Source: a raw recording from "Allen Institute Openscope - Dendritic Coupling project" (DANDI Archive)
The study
Awake, head-fixed mice, free to run on a wheel, watch Gabor-patch sequences or natural movies while a dual-beam two-photon mesoscope records two depths of visual cortex at once. The project asks whether coupling between apical dendrites and cell bodies depends on how well visual input matches predictions.

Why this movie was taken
It is one of many recordings, not chosen for what it shows, here with movies in their habitual forward direction. Male mouse 656228 (Cux2-CreERT2;Camk2a-tTA;Ai93, 97 days old), lateromedial visual area (LM). Layer 2/3 pyramidal neurons express GCaMP6f (brighter when calcium rises). Left: nominal 48 µm, aimed at apical dendrites, may include upper somata. Right: nominal 150 µm, aimed at cell bodies. Bright cells can ghost at the same spot in the other panel. Movies: 'Touch of Evil' 0.7-9.8 s, 'flower' 10.8-19.8 and 20.8-29.8 s, 'Touch of Evil' 30.8-39.8 s, 'worms' 40.8-49.8 s; blank between. Mean running speed is 6 cm/s in the first 2.5 s, then 0. The excerpt lasts 50.12 s: 160 frames, each averaging 3 raw frames (9.5 Hz), so about 0.3 s apart. Motion-corrected and denoised by the authors; fixed contrast per panel; panels shrunk; scale not recorded.

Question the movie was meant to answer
Does calcium signal change in either plane during the movies, blanks or running, and if so where and when?

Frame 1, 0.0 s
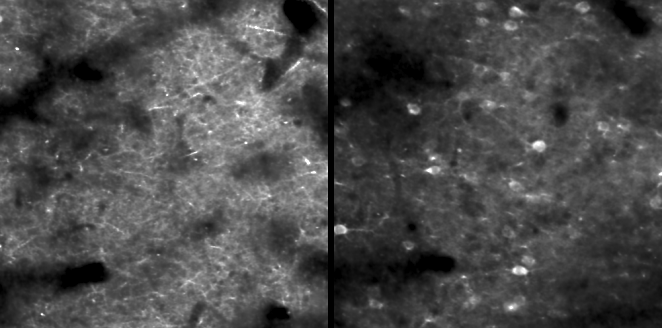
Layer 2/3 pyramidal neurons of area LM are being sampled at two levels: near the pial surface, where their apical tufts collect long-range and feedback input, and about 100 µm deeper, where their cell bodies integrate input and fire. Spikes open voltage-gated calcium channels. In tufts, calcium can also enter through NMDA receptors, back-propagating spikes or local dendritic spikes, and GCaMP6f brightens for some hundreds of milliseconds. The experiment asks whether the two compartments follow each other as visual input, its predictability and running change.

The shallow plane is a dense felt of fine processes, with a few brighter dendrite segments lying in plane and small puncta that are probably dendrites crossing it. Deeper, scattered somata appear, many as rings because GCaMP is largely excluded from the nucleus. Blood vessels, which lack indicator, form dark gaps and shadows, some at matching places in both planes.

The screen is still blank, and the mouse is running on average during these first seconds, so locomotor arousal may already be raising excitability. Several somata and dendrite segments are bright, but one frame cannot separate recent firing from strong expression or high resting calcium. This frame therefore serves as a reference, not proof of a quiet baseline.

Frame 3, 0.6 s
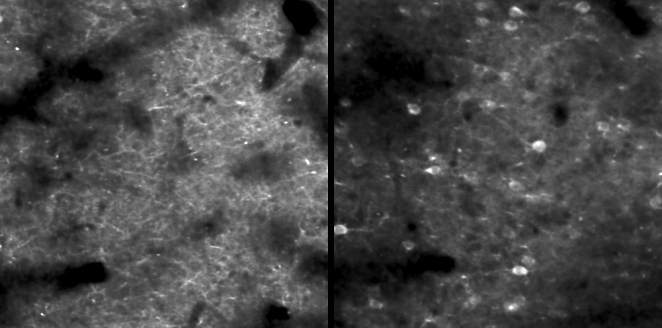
Several apical dendrites are coming down from a calcium event that began before or at the start of the excerpt. The segment near the upper vessel, the one running along that vessel's flank and many short pieces scattered across the neuropil all dim stepwise over 0.6 s, the first two losing more than half of their extra signal. That pace fits calcium being pumped and buffered away while GCaMP6f unbinds. Tissue shifting out of focus is less likely, because neighbouring fine processes and bright puncta stay sharp.

Their parallel decline suggests a shared event, either branches of one or a few tufts invaded by back-propagating spikes or several neurons recruited together, perhaps during running. The frames cannot tell these apart. One bright pair of spots near the edge of the field fades later, so it probably belongs to another event.

In the deeper plane no distinct soma falls in step. A faint hazy patch beside the large vascular shadow dims by about a third, so an out-of-focus parent cell is possible but not shown. The screen is still blank, so the movie did not cause this event.

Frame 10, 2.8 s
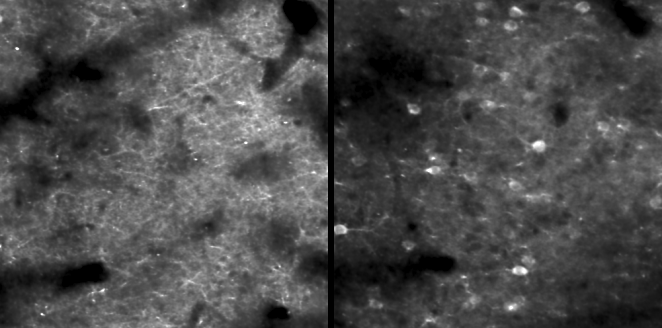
Touch of Evil has come on, but area LM answers with only a few local calcium changes. In the deeper plane, one short process, probably a dendrite, lights up at 0.9 s, stays bright at 1.3 s and has largely faded by 1.9 s. That time course fits a brief burst or local dendritic event, then calcium clearance. Its onset just after the movie begins allows a visual trigger, but one event cannot separate this from spontaneous or running-related activity. No matching spot appears in the shallow plane, so a ghost is unlikely.

A faint soma at the edge of the large vascular shadow dims gradually and nearly merges with the neuropil, suggesting falling calcium. Its decline is slower than that of the early dendritic event.

In the shallow plane, several bright segments and puncta toward one edge also subside. The brightest somata hold steady, so their brightness probably reflects expression or sustained calcium more than a response to the movie.

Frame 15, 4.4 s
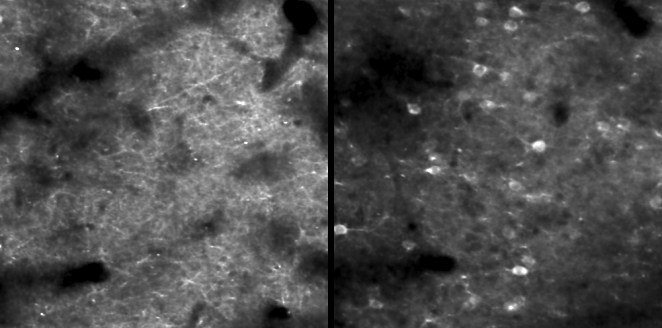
About 2.7 s into the film clip, an apical dendritic network fires a brief, widespread calcium event. A curved shallow dendrite and several short segments scattered from it down to the lower vessel brighten together, peak at 3.5 s, are dimmer by 3.8 s and are almost gone by 4.1 s. Such synchrony suggests branches of one or a few tufts engaged by back-propagating spikes or dendritic regenerative events, followed by rapid calcium clearance.

In the deeper plane, a short process peaks at the same time and a hazy patch, probably a soma just out of focus, peaks about 0.3 s later. Neither has a shallow signal above it, so ghosts are unlikely and the two depths really are active together. That fits coupling or common input, without showing that they belong to the same cells.

Smaller events surround this one. A separate pair of shallow spots near the lower vessel peaks at 3.2 s, before the main group. A dendrite segment beside the upper vessel flares from 3.8 s, peaks at 4.1 s and is still fading at 4.4 s; a small deep spot close to it follows the same course, perhaps the same cell's trunk. A ring-shaped deep soma brightens only at 4.4 s, probably through spiking. Running has averaged zero since 2.5 s, making concurrent locomotion an unlikely driver.

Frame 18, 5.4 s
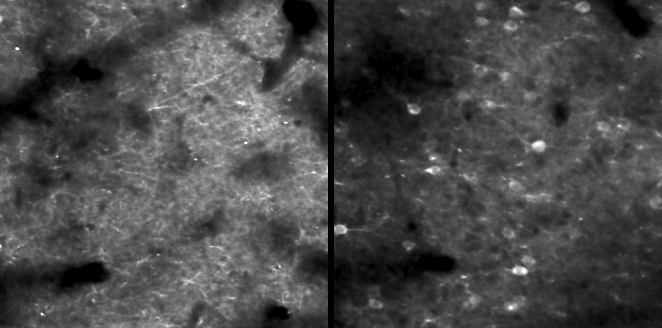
Two layer 2/3 neurons in the deeper plane fire one after the other, each with a calcium transient of its own. The ring-shaped soma that came up at 4.4 s is still bright, perhaps slightly brighter, at 4.7 s, then falls sharply by 5.0 s and is a faint ring by 5.4 s. A second soma, well away from it, lights up at 4.7 s, stays bright at 5.0 s and has mostly faded by 5.4 s. The fast rise and sub-second fall fit short spike bursts followed by calcium clearance and GCaMP6f unbinding. Neighbouring somata hold steady, so neither movement nor a field-wide change explains them.

The shallow plane shows no comparable transient, so these bursts did not visibly engage the sampled tufts; their own apical branches may lie elsewhere or respond too weakly to detect. With the mouse still, scenes in the clip could be driving different neurons in turn, but spontaneous firing would look the same without repeats.

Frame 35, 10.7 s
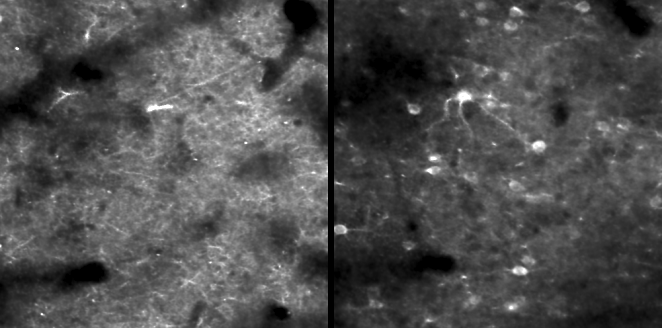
A layer 2/3 neuron in the deeper plane undergoes the strongest calcium event so far, filling its soma and several radiating dendrites. At 9.8 s these dendrites were barely visible, but at 10.7 s they can be followed for several soma widths, which fits a spike burst back-propagating into them. In the shallow plane, a short thick segment, a branched one beside the upper vessel and a third beyond it also brighten. None lies where the soma's ghost would fall, so the two depths really are active together. The shallow segments may be this cell's tuft, but co-active neighbours would look the same.

Earlier, a short deep process in the upper field flares at 5.7 to 6.0 s. The lower soma that fired at 4.7 to 5.0 s then bursts a second time, more strongly, at 6.0 to 6.3 s and is a faint ring again by 7.3 s. Neither has an obvious shallow partner. After about three quiet seconds, a few small deep structures flare at 10.4 s, just before the large event.

The large event falls around the blank between clips, with the mouse still. It could be an offset response or spontaneous firing; since it sits so near the flower onset at 10.8 s, an onset response is not fully excluded.

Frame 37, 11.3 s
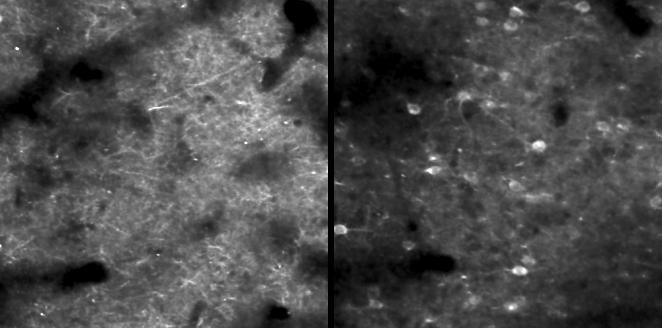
The strongly active deep neuron is clearing its calcium load, and the shallow dendrites that lit up with it decline alongside. Its soma has lost about a quarter of its signal at 11.0 s and about three quarters by 11.3 s, when only the nearest stretches of its dendrites stand out. Thin dendrites often clear calcium faster because of their high surface-to-volume ratio, though a weaker signal would also sink into the neuropil sooner. In the shallow plane, the branched segment beside the upper vessel, the thick segment and the one beyond the vessel all fade over the same 0.6 s. This matched decay strengthens the case for a shared event, but not for a shared cell.

A small soma deeper in the field also dims, while most neighbours hold steady.

The whole rise fell within the single averaged sample at 10.7 s and the signal was already falling at 11.0 s. That makes a response to flower onset at 10.8 s less likely, without ruling it out, because the sample may straddle the onset. No other neuron clearly brightens in these first moments of the new clip.

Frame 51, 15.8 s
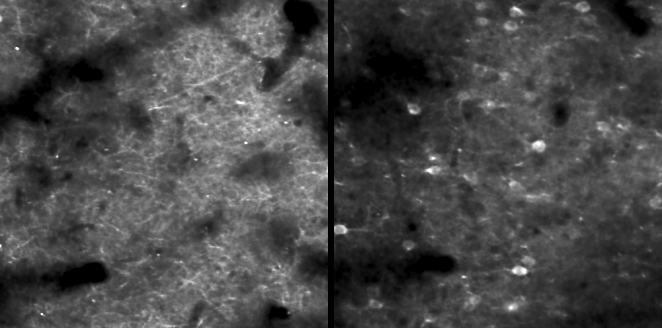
Between about 2.4 and 3.7 s into the flower clip, a few deep layer 2/3 neurons fire in staggered bursts, each probably just a few spikes. A small structure in the upper field, perhaps a dendrite or soma edge, flares from 13.2 s, peaks at 13.6 s and has mostly subsided by 14.2 s. A faint soma beyond the steadily bright cell emerges at 13.6 s, peaks at 13.9 s and sinks back by 15.1 s. One of two neighbouring somata flares at 14.2 s, peaks at 14.5 s and is near its earlier level by 15.1 s, while its neighbour barely changes, so firing is cell-specific.

Meanwhile the strongly active neuron finishes clearing its calcium: its dendrites fade into the neuropil and its soma is a faint patch by 15.8 s. The long shallow dendrite also dims slowly, but no shallow segment clearly flares with the deep bursts. None of the cells that fired 2.5 to 5.6 s into Touch of Evil repeats its burst here.

With the mouse still, particular scenes may drive these cells. The flower repeat at 20.8 s offers a test: matching responses would be expected near 23.6, 23.9 and 24.5 s.

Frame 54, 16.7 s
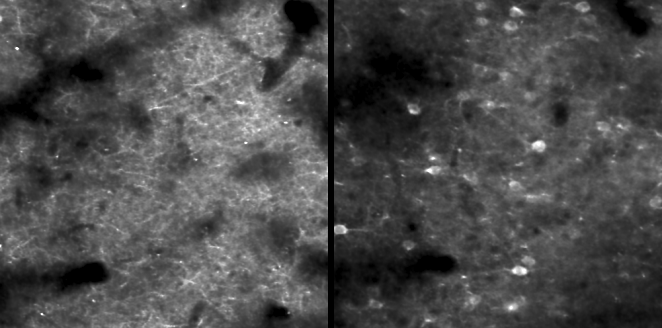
Neither depth of area LM shows a clear calcium transient in this stretch, five to six seconds into the flower clip. The deep somata hold their brightness from 15.8 to 16.7 s, the neuron that fired so strongly around 10.7 s stays faint, and the shallow dendrites and surrounding felt of processes are stable too.

Continued visual input is therefore not enough to keep these layer 2/3 cells visibly active. Sparse firing is typical of this layer in other recordings, where strong inhibition and selective tuning leave most cells silent for most scenes. Isolated spikes or weak synaptic input could still be present, since GCaMP6f signals that small may be lost in averaging and denoising.

The brightest somata staying level without flicker again favours strong expression or high resting calcium over repeated bursting. If the clip's content sets this lull, the repeat should be similarly quiet around 25.8 to 26.7 s.

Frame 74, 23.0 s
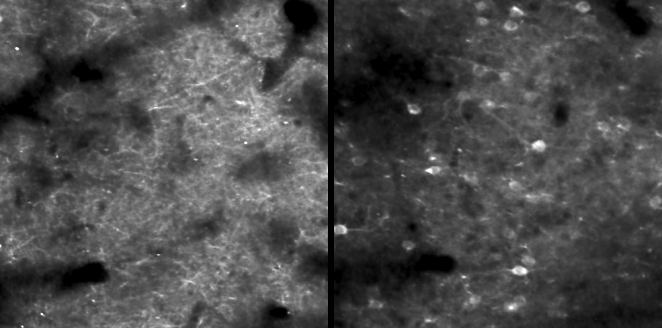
Separate groups of shallow dendrites fire brief calcium events while the distinct deep somata stay near their earlier levels. From 17.3 to 18.0 s, a process near one corner and several short segments at the far side of the field flare close together, and all are gone by 18.9 s. At 19.2 s, the segment beside the upper vessel and the one on its flank brighten together with scattered pieces in the opposite part of the field; all peak at 19.5 s and sink back by 20.8 s.

This second set is the one that dimmed together at the start, the same branches in the same pattern, so it probably belongs to one tuft or to reliably co-active neurons. Because the mouse is now still, running is not required. A faint hazy patch in the deeper plane, beside the vascular shadow, rises with it again, so an out-of-focus parent cell is possible; local dendritic spikes or back-propagation from unsampled somata would also fit.

The event begins about 0.6 s before clip offset at 19.8 s, so it is not an offset response. Soon after the flower repeat starts, the deep process that fired at 0.9 s flares again at 20.8 to 21.1 s, about 0.3 s after onset both times. It did not respond at 10.8 s, so an onset response is plausible but unreliable. Comparable times for the dendritic events would be about 28.0 and 29.5 s.

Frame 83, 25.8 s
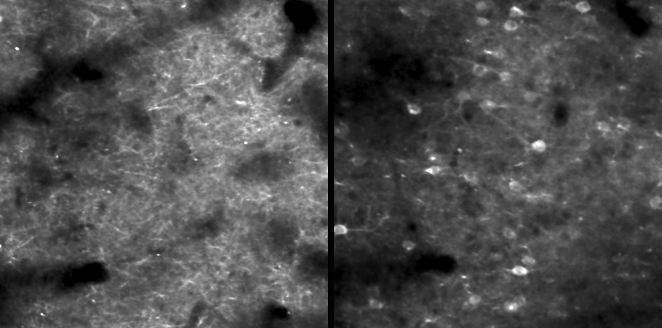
Area LM runs through a staggered sequence that it has already played once, in the first Touch of Evil showing. At 23.3 to 23.6 s, the curved dendrite and scattered shallow segments down to the lower vessels flare together with a short deep process, and all have largely faded by 24.0 s. A hazy deep soma rises with them and is near its earlier level by 24.6 s. These are the same structures that fired at 3.5 s.

Deep somata then fire without clear shallow partners: the upper ring-shaped cell at 24.6 to 24.9 s, the lower one at 24.9 to 25.2 s, and the short upper process at 25.8 s. Each is a repeat performer from 4.4 to 6.0 s, in the same order.

Measured from clip onset, the steps come at about 2.7, 3.8, 4.1 and 5.0 s, against 2.8, 4.0, 4.3 and 5.0 s in Touch of Evil. Yet this clip is listed as flower, and the first flower showing had no such sequence. Of its cells, only the soma that peaked at 14.5 s fires again, weakly, at 24.6 s, close to the same phase. The sequence therefore does not follow the listed title: the title may be wrong, or a recurring ensemble may be launched at a fixed time after onset on some showings.

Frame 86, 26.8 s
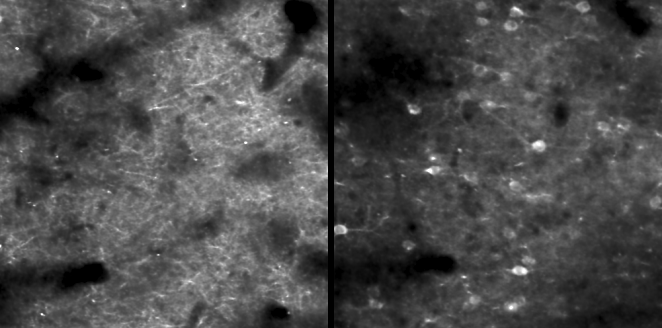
The sequence that began at 23.3 s plays its last step before area LM quietens. The lower deep soma, which fired at 24.9 to 25.2 s, brightens again at 26.2 to 26.5 s and is back near its earlier level at 26.8 s. Its second burst comes about 5.7 s after clip onset, matching its second burst in the first Touch of Evil showing (about 5.6 s), though it is weaker this time. The order and timing are kept while the size varies, as other work describes for mouse visual cortex during repeated movies (PMC8397750).

The short upper deep process that peaked at 25.8 s is still fading at 26.2 s and has nearly gone by 26.5 s, so its event was brief and probably confined to a short stretch of dendrite or to a cell mostly outside the plane.

In the shallow plane, no group of dendrites flares together. A small cluster of puncta dims after 25.8 s, and one spot on the long dendrite looks brighter at 26.2 s alone. That could be local synaptic calcium entry, but a single averaged frame is too little to call it an event.

The lull predicted from the first flower showing therefore fails in the deeper plane: at this phase the first showing was silent, and here one soma fires. This weakens the case that the flower clip's content sets the activity.

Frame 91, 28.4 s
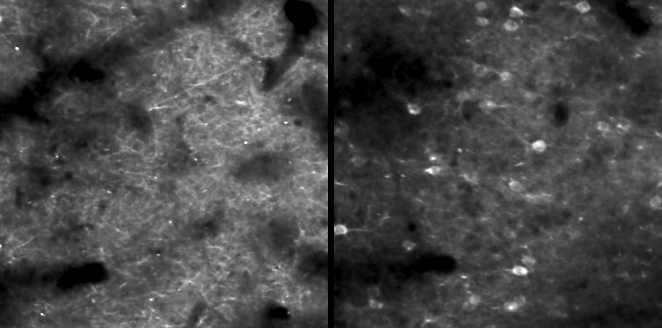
Two deep layer 2/3 neurons fire brief, staggered calcium transients. The soma at the upper edge of the field rises at 27.1 s, peaks at 27.4 s and is near its earlier level by 28.1 s. The other, beside a faint ring-shaped cell, rises at 27.4 s, peaks at 27.7 s with a short stretch of probable proximal dendrite, and has nearly returned by 28.4 s. These time courses fit short spike bursts, the second probably starting later. The ring-shaped neighbour does not flare and only dims slightly, so this is not a regional rise.

In the shallow plane, two short segments flare with the first soma, peaking at 27.4 s. One, an elongated process, lies almost directly above that soma and follows the same time course. It could be that cell's apical dendrite, which would be direct soma-to-dendrite coupling, but position and timing also allow partial ghosting. The other segment lies well away from the firing soma and is offset from the second soma, so a ghost is unlikely; it could be a local dendritic event or a back-propagating burst.

The shallow flare expected near 28.0 s from the first showing does not recur, and the matching phase of that showing had no clear somatic bursts. Both weaken strict scene-locking to the flower clip, though responses can vary from trial to trial.

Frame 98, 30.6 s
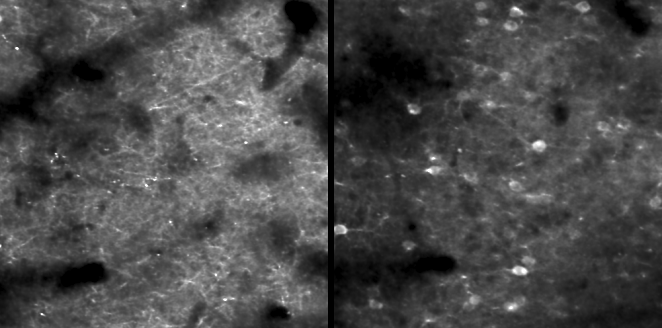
Two separate groups of shallow processes fire brief calcium events around the end of the flower clip, while no deep soma clearly flares. The segment beside the upper vessel and the one on its flank brighten from 29.3 s, peak together at 29.6 s and fade by about 29.9 s. This recurring pair peaked at 19.5 s in the first flower showing, so its phase repeats closely (about 8.7 and 8.8 s into the clip). The scattered partners that joined it then are not clearly seen now. Both events begin before clip offset, so an offset response is unlikely; late scene content or a fixed time after onset would fit, although the pair was also active before any clip.

At 30.6 s a different group lights up abruptly: clusters and a row of bead-like spots on the far side, with scattered spots elsewhere. These could be branches of a tuft crossing the plane, spines, or axonal boutons. This onset falls in or just at the end of the blank, so a response to the next clip is unlikely.

Deeper, a soma in the upper field dims slowly. Without deep partners, local dendritic spikes and back-propagation from unsampled cells both remain possible.

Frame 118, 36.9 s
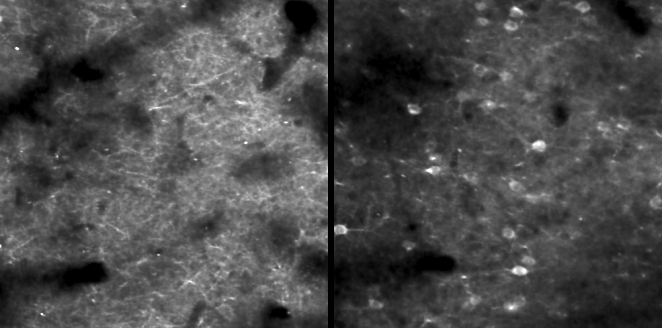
In the second Touch of Evil showing, area LM replays the sequence it played in the first. At 33.4 to 33.7 s, shallow segments near the lower vessels flare with the same short deep process and hazy deep soma, and all are gone or faint by 34.7 s. The upper ring-shaped soma then peaks at 34.7 s, with a small soma at the field's edge. The lower ring-shaped soma fires a burst at 35.0 s, falls almost to its resting ring by 35.6 s and fires a larger one at 36.3 s, while the short upper process flares at 35.9 s.

Measured from clip onset, these steps come at about 2.6, 3.9, 4.2, 5.1 and 5.5 s, within 0.3 s of the first showing (2.8, 4.0, 4.3, 5.0 and 5.6 s). The sizes differ: the curved dendrite barely responds and the upper soma is weaker, but the lower soma's second burst is stronger. Precise timing with variable size is what other work finds for repeated movies in mouse visual cortex (PMC8397750), so visual locking gains strong support. The catch is that the same sequence also ran in the clip from 20.8 s, listed as flower, so a replay at fixed times after onset is not excluded. Nothing shallow overlies the hazy soma, making a ghost unlikely.

The bead-like spots peak at 30.9 s and mostly dim by 31.8 s, and clip onset brings no broad response.

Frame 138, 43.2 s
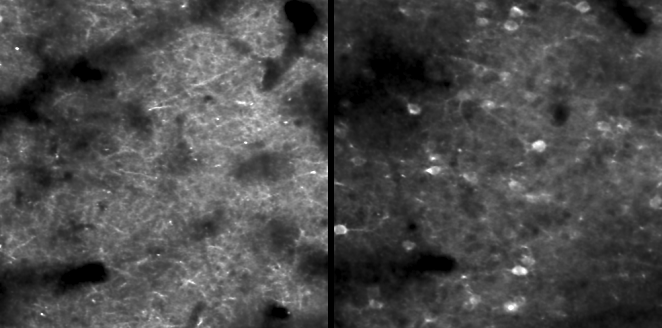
Late in Touch of Evil, an apical dendritic group fires a strong, brief calcium event. From 38.8 s, thick segments above and between the lower vessels flare together, peaking at 39.1 s; bead-like spots follow, peaking near 39.4 s, and most structures are near their earlier level by 40.0 s. The beads include the row that lit up at 30.6 s. Synchrony across the thick segments fits a back-propagating burst or a regenerative tuft event, in one cell or several. No deep soma clearly flares with them, so the parent cells may lie outside the sampled plane. The event comes 8.3 s into the clip, a phase with no match in the first showing.

A deep soma in the upper field brightens abruptly at 39.7 s, stays bright at 40.0 s and subsides, with a weaker second rise near 41.3 s, probably short spike bursts. Its onset coincides with clip offset at 39.8 s too closely to call it an offset response, and spontaneous firing would look the same.

The lower ring-shaped soma that last burst at 36.3 s sinks back to its resting ring by about 38 s. Around worms onset, only single structures respond: two short shallow segments at 40.3 to 40.7 s, in the blank, a deep soma at 41.0 to 41.3 s, another shallow segment at 41.9 to 42.2 s. The new clip evokes no broad response.

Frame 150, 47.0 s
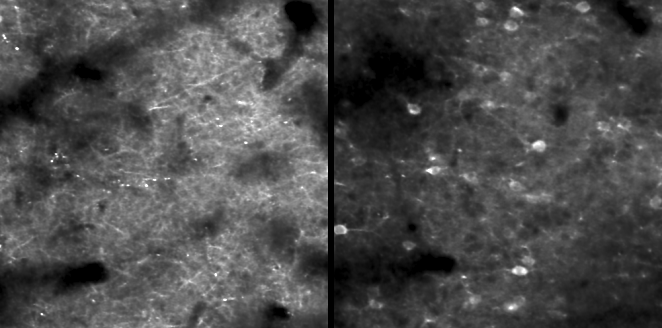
About six seconds into worms, an axon-like set of shallow processes becomes active while the deep somata stay quiet. Faint beads in a row across the neuropil appear at 46.3 s, are bright by 46.7 s and peak at 47.0 s, along with a cluster of spots nearby and a few near the upper corner. Bright, separated spots with little signal between them fit boutons of a layer 2/3 axon, where calcium channels concentrate, though spines or crossing dendrites remain possible. The rise over at least two samples suggests a spike train more than a single spike, and joint onset at distant sites fits one branching axon or several co-active ones. The same beads, in the same positions, were active from 30.6 s and again near 39.4 s, so this is one recurring set. Its first appearance straddled a blank, so no single scene or clip phase explains all three.

Earlier, activity is confined to single structures. A lower deep soma has a small transient at 43.2 to 43.5 s, one shallow spot flares from 43.5 s and fades slowly, and a hazy deep patch brightens at 43.8 to 44.1 s. No deep soma fires with the beads, so their source is probably outside the plane. With worms shown once and the mouse still, a visual trigger cannot be tested.

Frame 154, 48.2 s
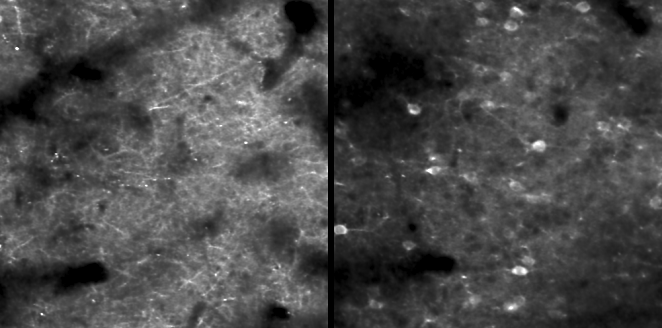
The axon-like set slows or stops firing and sheds part of its calcium, while a separate shallow process and one deep soma have brief events of their own. The row of beads, the cluster nearby and the small spots near the upper corner all dim from 47.3 s, and by 48.2 s they keep roughly half of their peak signal. This shared decline, after their joint rise, supports one branching axon or a few co-active ones. It is slower than the decay of most dendritic events here, so continued low-rate firing or slow clearance in boutons is likely.

Close to those corner spots, a continuous thin process brightens by 47.6 s, peaks at 47.9 s and is dimming at 48.2 s. Its unbroken signal suggests a dendrite rather than boutons, and it rises as the beads fall, so it was probably driven separately. Its shape and position match the corner process that fired at 18.0 s. Both peaks come about 7.1 s into a clip, but the clips have different titles and its earlier companions stay silent.

In the deeper plane, one of the usually steady ring-shaped somata, beside the vascular shadow, brightens by nearly half at 47.6 to 47.9 s and is nearly back at 48.2 s. It is timed like the corner process, but they lie far apart and no link is shown.

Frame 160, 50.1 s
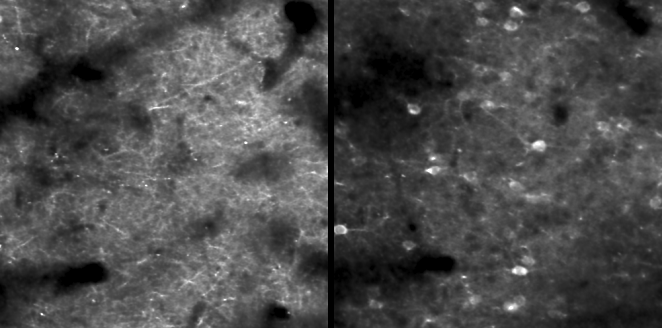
About 8.4 s into worms, an apical dendritic group fires one last brief calcium event. At 49.2 s a thick segment above the lower vessels, a short one below it and a curved one between the vessels light up together with nearby spots. They begin dimming by 49.5 s and are close to their earlier level by 49.8 s. That abrupt, shared rise fits a back-propagating burst or a regenerative tuft event, in one cell or several.

The same branches fired at 39.1 s in nearly the same pattern. The two events fall 8.3 and 8.4 s after clip onset, but the clips have different titles, so shared scene content is an unlikely cause; time since onset or a recurring spontaneous ensemble fits better. The event precedes clip offset, ruling out an offset response.

The axon-like beads become active again just before it. Several, most clearly at one end of the row and near the upper corner, regain much of their brightness at 48.9 to 49.2 s and then decline to 50.1 s, while others change little. The beads also accompanied the 39.1 s event, peaking slightly after it, so axon and dendrites may share input, though the beads fire without this group at 30.6 and 47.0 s. The deep somata hold steady, leaving the source unsampled.

